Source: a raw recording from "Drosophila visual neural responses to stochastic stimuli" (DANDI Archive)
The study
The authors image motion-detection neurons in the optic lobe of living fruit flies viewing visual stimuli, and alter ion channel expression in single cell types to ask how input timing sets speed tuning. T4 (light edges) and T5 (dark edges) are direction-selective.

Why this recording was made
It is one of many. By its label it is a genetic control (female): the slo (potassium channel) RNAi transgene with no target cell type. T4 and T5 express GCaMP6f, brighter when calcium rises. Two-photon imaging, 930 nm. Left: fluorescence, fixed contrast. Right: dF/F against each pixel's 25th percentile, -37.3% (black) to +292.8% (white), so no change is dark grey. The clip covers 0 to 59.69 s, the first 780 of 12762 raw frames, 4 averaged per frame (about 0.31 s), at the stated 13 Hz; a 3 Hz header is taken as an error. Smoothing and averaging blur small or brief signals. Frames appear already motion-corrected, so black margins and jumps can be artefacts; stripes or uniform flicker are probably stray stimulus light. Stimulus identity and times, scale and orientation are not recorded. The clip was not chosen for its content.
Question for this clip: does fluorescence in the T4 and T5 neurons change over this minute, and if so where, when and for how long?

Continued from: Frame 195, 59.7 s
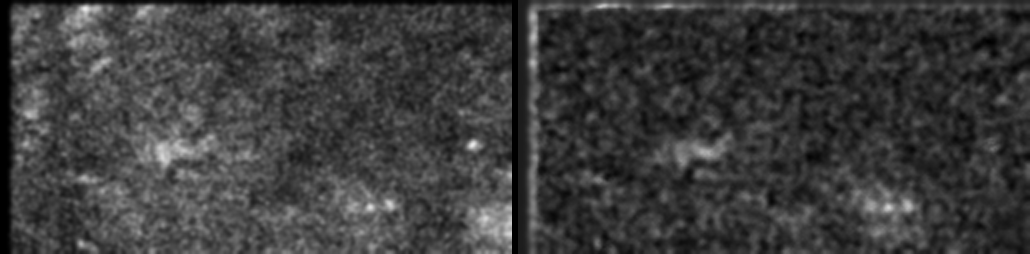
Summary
T4 and T5 compute motion direction. From other work, T4 answers moving brightness increments and T5 decrements [PMC7069908], and depolarisation admits calcium, which GCaMP6f reports with a lag. Here most neuropil stayed near baseline between brief, travelling responses. From 11.1 s two neurite groups lit up near the lower edge and advanced toward the upper edge, building the saturated band at 12.9 s, gone by about 14 s. A weak response at 23.7 to 24.3 s shifted the same way. From 32.9 s, strongly at 33.5 s, activity ran in reverse, from the upper to the lower edge, ending by 35.4 s. A weak response at 46.5 to 47.4 s followed part of that path. From 59.1 s a third strong-type response retraced the first, with matching sites at 11.7 and 59.7 s. The whole field also brightened by about 20% near 8 to 13 s and 32 to 38 s and again from about 56 s, and dimmed near 20 to 26 s and 45 to 50 s. It added equally to dim and bright tissue, so it is probably stray display light. Strong responses came with brightening and weak ones with dimming, so moving light and dark edges are the likely drive. Steady landmark spots flickered mainly through movement.

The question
Yes. Fluorescence changes locally and briefly: strongly at 11.1 to about 13.8 s and 32.9 to 35.1 s (2 to 3 s each), weakly for about a second near 24.0 and 46.8 s, and again from 59.1 s, cut off by the end. The upper neuropil reaches the top of the dF/F scale at 12.9 and 33.5 s, and neurites toward the lower edge at 34.5 s. The 24.0 and 46.8 s responses are less certain than the strong ones because movement is present. The slower field-wide change is real in the image but probably not calcium. Averaging could hide very brief events and saturation hides peaks. The clip cannot identify the stimulus, layer, T4 versus T5, or any slo effect.

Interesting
1. The responses look stimulus-locked. Two other flies with the same label responded near 12 and 34 s with the same reversal of travel, one also at 23 to 26 and 45 to 47 s, and all three other flies checked shared the slow background. Confidence is high for a shared programme, low for its content. Align the full recording to the stimulus log.

2. Nearly the same upper site is active late in the first response and early in the second, as expected if opposite sweeps cross one retinotopic map. Direction-selective neurons should not respond equally to both, so different T4 or T5 subtypes may share this site. Confidence is moderate for the reversal, low for cell identity. Map receptive fields with moving edges and add a layer marker.

3. In this fly responses during dimming were weak, yet in another control fly they were strong. The imaged plane may hold more T4 than T5 signal, or the dark edges may have missed these columns. Confidence is low. Label T4 and T5 separately and image the volume.

